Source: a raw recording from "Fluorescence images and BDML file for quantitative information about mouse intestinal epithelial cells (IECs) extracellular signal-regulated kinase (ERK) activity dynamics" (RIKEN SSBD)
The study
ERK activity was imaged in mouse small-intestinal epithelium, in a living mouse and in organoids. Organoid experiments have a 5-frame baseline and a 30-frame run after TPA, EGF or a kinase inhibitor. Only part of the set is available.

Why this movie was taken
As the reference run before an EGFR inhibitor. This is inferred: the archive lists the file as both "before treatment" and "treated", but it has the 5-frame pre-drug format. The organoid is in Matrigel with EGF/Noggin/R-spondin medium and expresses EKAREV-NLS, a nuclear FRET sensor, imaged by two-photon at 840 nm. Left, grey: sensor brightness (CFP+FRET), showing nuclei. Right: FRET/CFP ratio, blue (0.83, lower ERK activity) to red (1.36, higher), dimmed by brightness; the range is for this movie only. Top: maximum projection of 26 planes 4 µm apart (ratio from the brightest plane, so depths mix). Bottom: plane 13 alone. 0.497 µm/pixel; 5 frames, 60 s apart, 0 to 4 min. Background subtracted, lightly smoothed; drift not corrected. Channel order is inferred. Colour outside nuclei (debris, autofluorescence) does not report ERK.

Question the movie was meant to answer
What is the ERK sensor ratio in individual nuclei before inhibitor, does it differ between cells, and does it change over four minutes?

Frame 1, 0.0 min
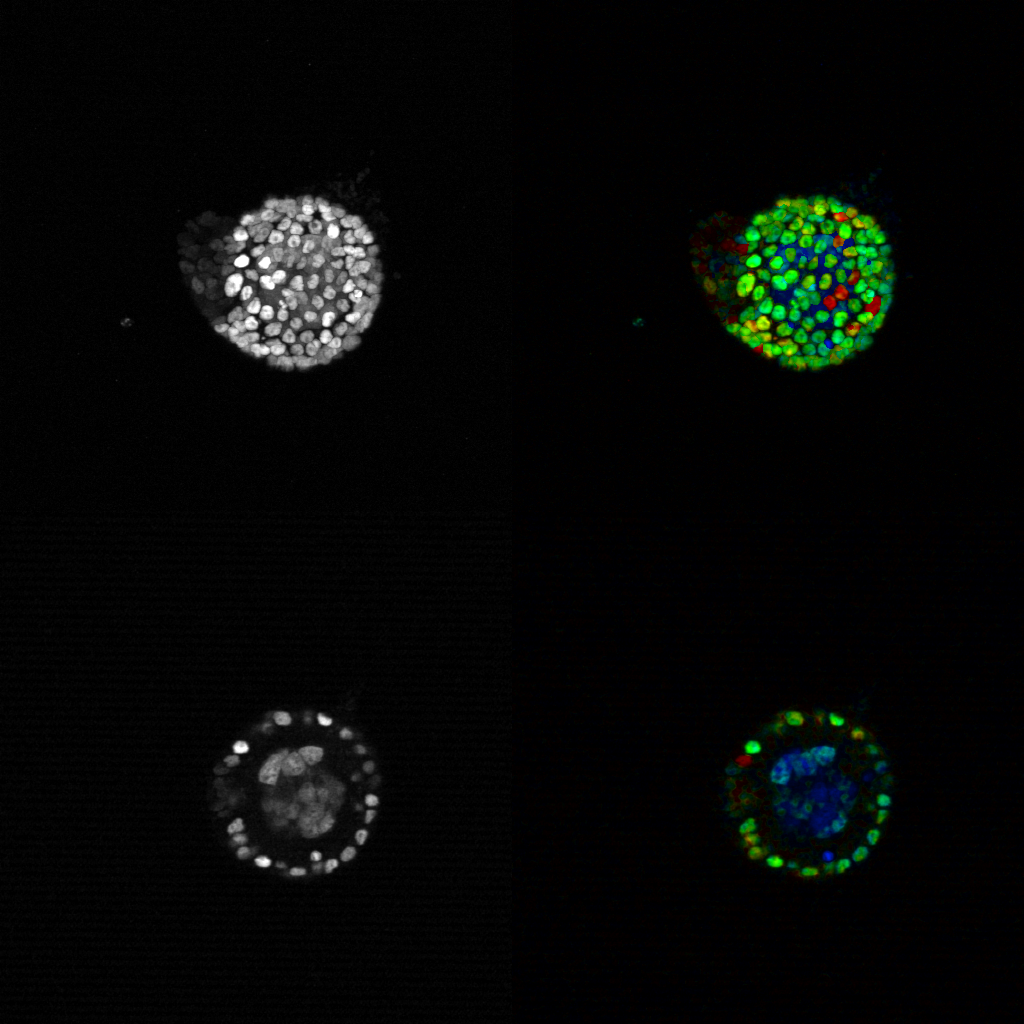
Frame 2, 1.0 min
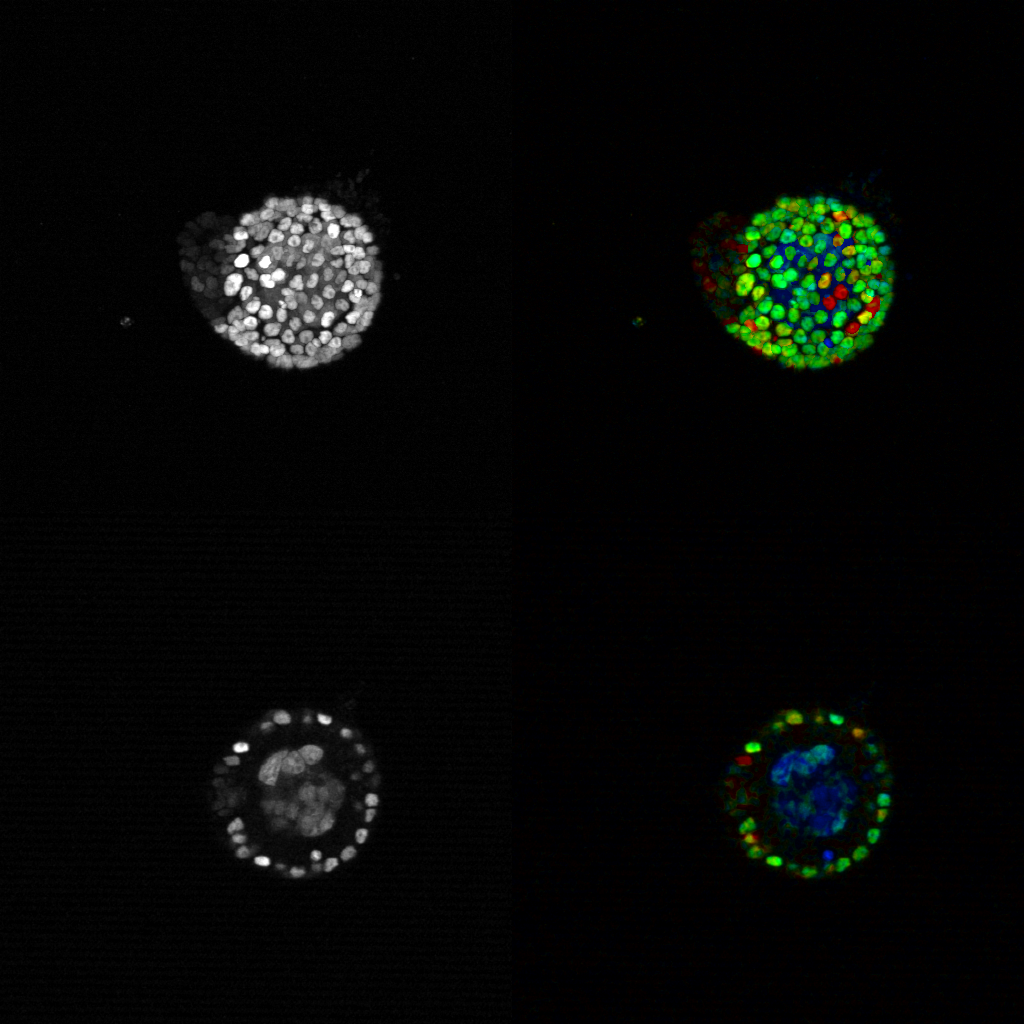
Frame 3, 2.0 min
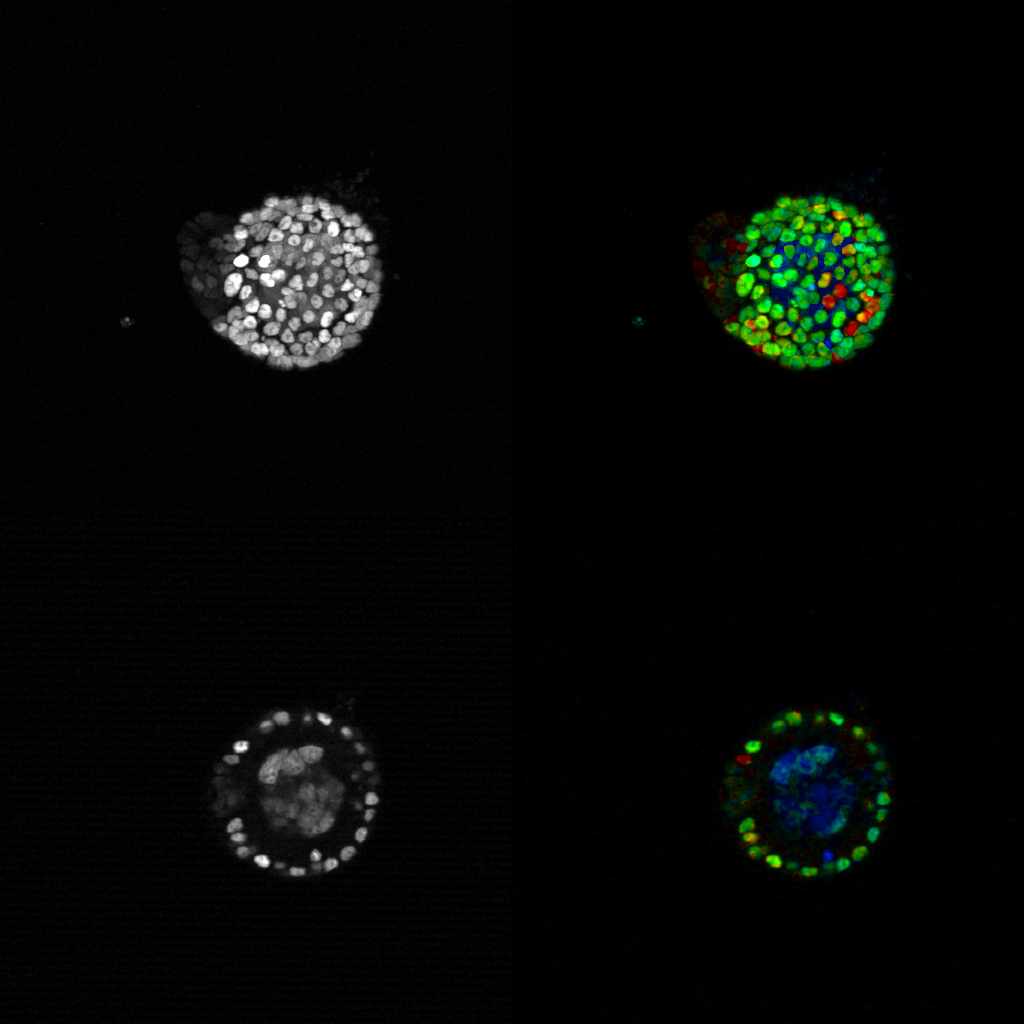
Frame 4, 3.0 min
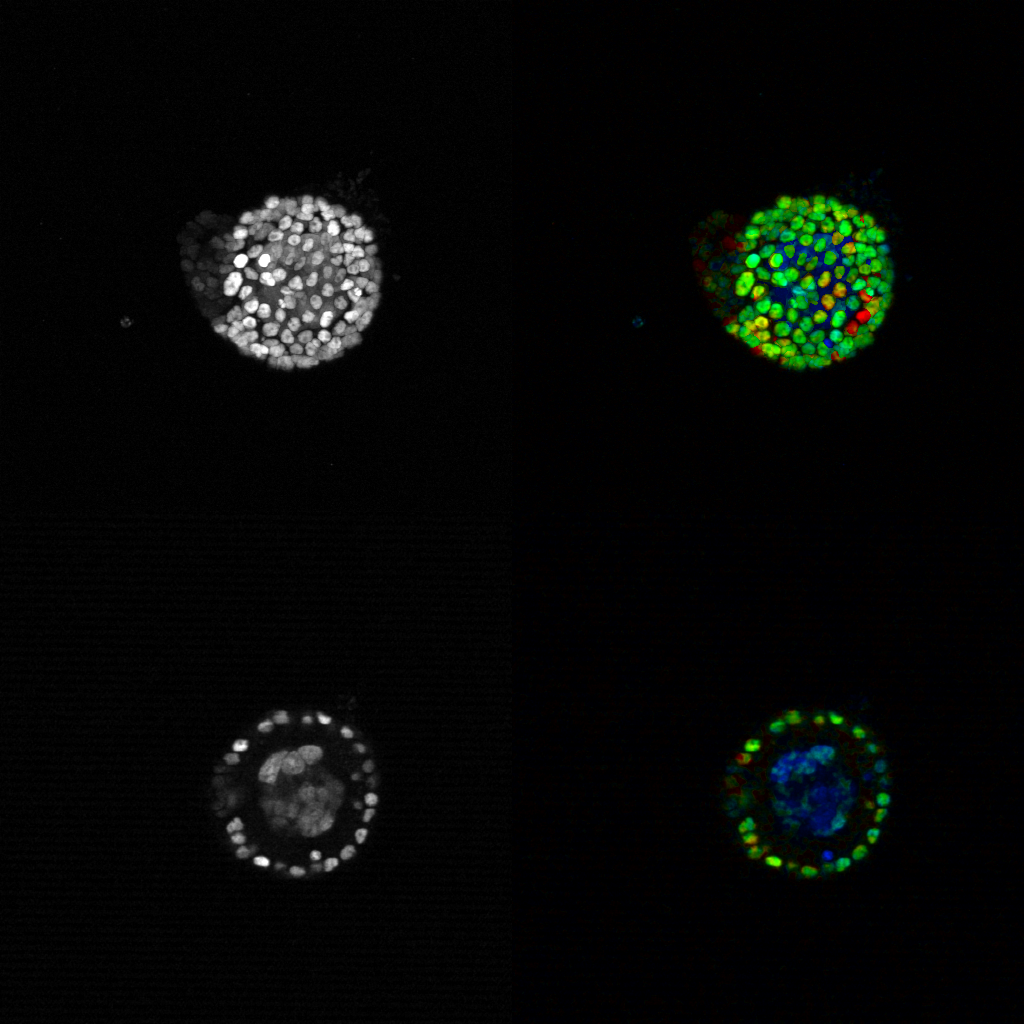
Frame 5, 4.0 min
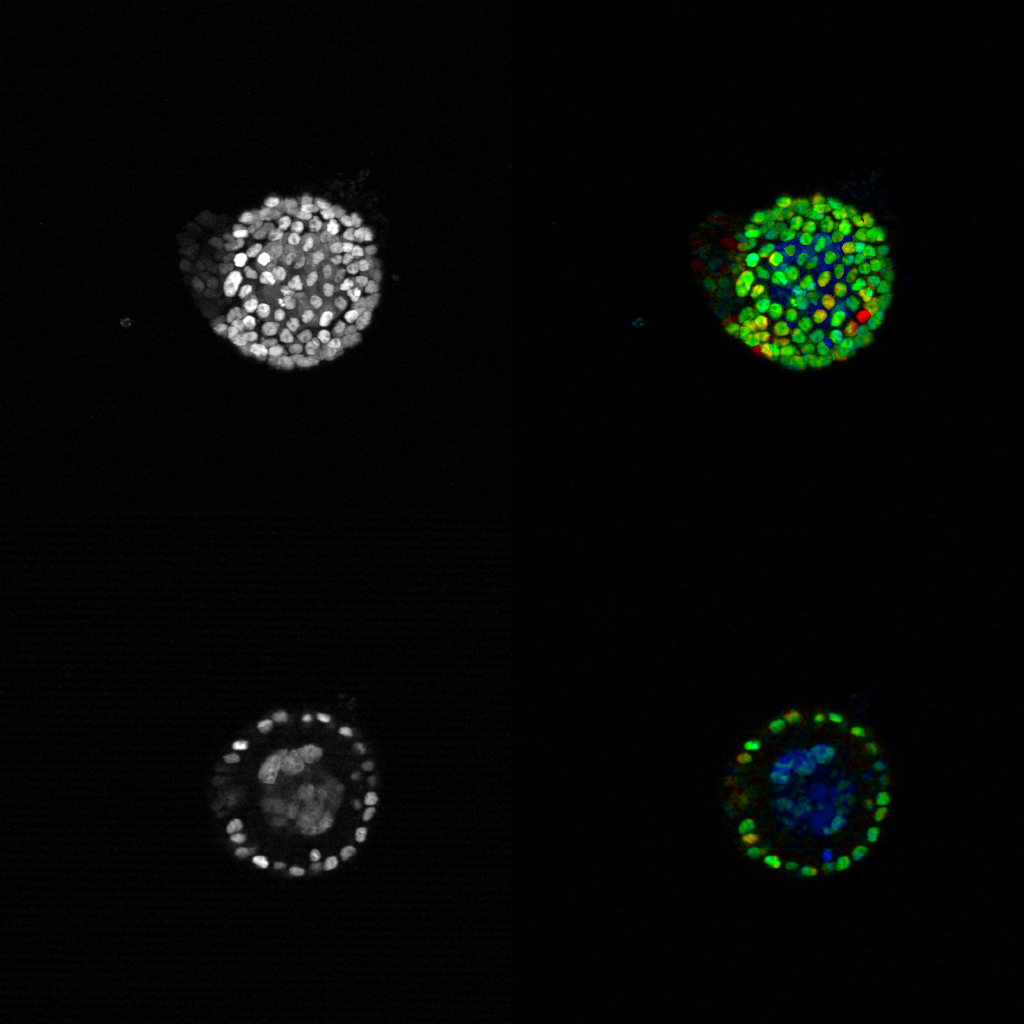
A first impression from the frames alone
Possible inward hand-over of ERK activity, out of simple neighbour order. In the frames, the rim-side nucleus is high at 0-1 min and eases from 2 min. The middle nucleus climbs from mid-range to strongly high by 3 min and stays there at 4 min. The nucleus beyond it is already high at 1 min and eases at 4 min. Release of EGFR ligand by one cell to its neighbours is known in other epithelia and would explain the handover. The farther cell peaking before the middle one does not fit a plain nearest-neighbour wave. My inference is that either each cell has its own delay (receptor level, feedback) or two separate sources are active. With this few cells, coincidence remains possible.

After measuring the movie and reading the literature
Staggered ERK pulses in neighbouring gut cells
In one mouse gut organoid, three cells lying side by side in the projected image raised or lowered a growth signal (ERK) at different minutes; the changes are real, but five frames cannot show that one cell triggered the next, and separate pulses in single cells explain them at least as well.

What this finding most needs cannot be tested here: contact between the cells in depth, true peak times, and the effect of blocking ligand shedding. The neighbour test that could be run did not show a significant hand-over, and it would often miss a single one.

The ratio changes themselves are seen in three of three named nuclei. The rim nucleus starts at the top of the colour range (1.36) and falls to 1.17. The middle nucleus climbs from 1.13 to the ceiling by 3 min. The one beyond goes from 1.27 to the ceiling and back to 1.25. Their brightness is steady, the organoid's mean ratio is flat, and drift is small. A fourth nucleus probably pulses too, but a bright body half covers it.

The cluster is visible only in a maximum projection whose colour comes from the brightest plane. Mixing of depths could have made cells look adjacent, and a change of plane could change colour. Steady brightness argues against the second. Changes above 0.12 also occur in the single plane (7 of 29 nuclei, at most 0.20), though not in these cells. Clipping hides all three peaks, so the peak order is uncertain.

Nine of 100 automatically found nuclei pulse, or 12 of 102 with two placed by hand. Neighbouring riser-faller pairs number 3 against about 1 expected, p 0.059-0.089, or 1 against 1 with another segmentation. Adding cells from the cluster by hand gives p 0.019, which is circular. The test found one injected pair in 11 of 25 trials and four in 21 of 25. None of three other baselines shows an excess; one of them had no fallers and so says nothing.

Some results go against purely independent cells. High-ratio nuclei cluster in this organoid (p 0.011-0.046), and pulse range clusters in the CHIR baseline (p 0.003). A patch of similar cells or local signalling could cause either.

The probable source, PMC5988836 (inferred), reports spontaneous pulses in this medium without observed propagation, and propagation once EGF was removed, diminished by an EGFR or metalloproteinase inhibitor. It also reports propagation in living crypts.

I favour separate single-cell pulses (about 70%), then ligand spread (15%), a shared local cause (10%) and artefact (5%). These are judgements. Neither independence nor mechanism was shown. What remains as new is only a possibility, resting on one cluster in one of four baselines: a short local sequence in EGF-containing medium.

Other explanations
1. Cell-to-cell spread by shed EGFR ligand (about 15%). Count: 1 cluster of 3-4 cells in 1 of 4 baselines. For: adjacent in projection; middle and upper cells rise as the rim cell falls; spread occurs in crypts in vivo and in EGF-free organoids; 7 um over about 2-3 min (2-4 um/min, inferred from clipped traces) is of the order of the 1.5 um/min in skin. Against: not observed in ENR medium by the source paper; no significant pair excess with automatic nuclei; none in 3 other series; the order fits no single source. No inhibitor test exists for this movie.
2. A shared local cause: a patch of pulse-prone cells, or a dying cell (about 10%). For: the clustering of high-ratio cells; a small saturated lobed body beside the rim and upper cells in 5 of 5 frames; apoptosis starts ERK waves in human colon monolayers. Against: no death or cell-type marker; the body is unchanged.
3. Projection or z-drift artefact (about 5%). The cluster exists only in the maximum projection, which mixes depths, and a change in which plane is brightest could alter colour. Against: steady grey level and shape, quiet neighbours; changes above 0.12 also occur in the single plane (7 of 29 nuclei here, but largest only 0.20, and noisier or exposed to z drift). Not excluded for this trio, because its single planes are unavailable.
Sensor check: TPA ratio 1.035 at frame 1, still 1.027 at frame 11, then 1.314 at frame 21 and 1.390 at frame 30, so the decoding detects a rise, but late. In CHIR_EGFRi, fallers per 5-frame window were 10, 5, 9, 0, 0, 0, 0; the drug was in from the second window, so loss was delayed, and 13 of 58 nuclei still varied above 0.12 in the last window.

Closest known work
Nearest: PMC5988836 (opened): same sensor, organoid type and medium; spontaneous pulses in ENR, propagation in EGF-free organoids and in vivo. Left as new: only the possibility of a local sequence in ENR, which is untested here. PMC4337632 (opened passages): radial ERK spread in mouse skin, 1.5 um/min, about 50 um reach; other tissue, many cells. PMC9499537 (opened passages): apoptosis-triggered ERK waves in human colon monolayers; other reporter and geometry. PMC8548211 (opened passages): redundant EGFR ligands carry ERK waves in MDCK; bath ligand did not restore them. PMC6387119 (opened passages): review of pulses and propagation. PMC11308913 (abstract only): ARCOS detection of collective ERK events.

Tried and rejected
Watershed tracking kept only 21 of 48 regions and was replaced by blob seeds with template tracking. Automatic seeds missed the rim and upper cells; adding them by hand gave p 0.019-0.025, set aside as selection bias because they were chosen from the cluster. The first neighbour tests in baseline_20160907 and baseline_20160927 placed several seeds on one large nucleus (labels); repeated with one seed per nucleus. The one-frame-lag test is weak (20 injected pairs found half the time). Bleaching, lateral drift and brightness change were rejected as causes.

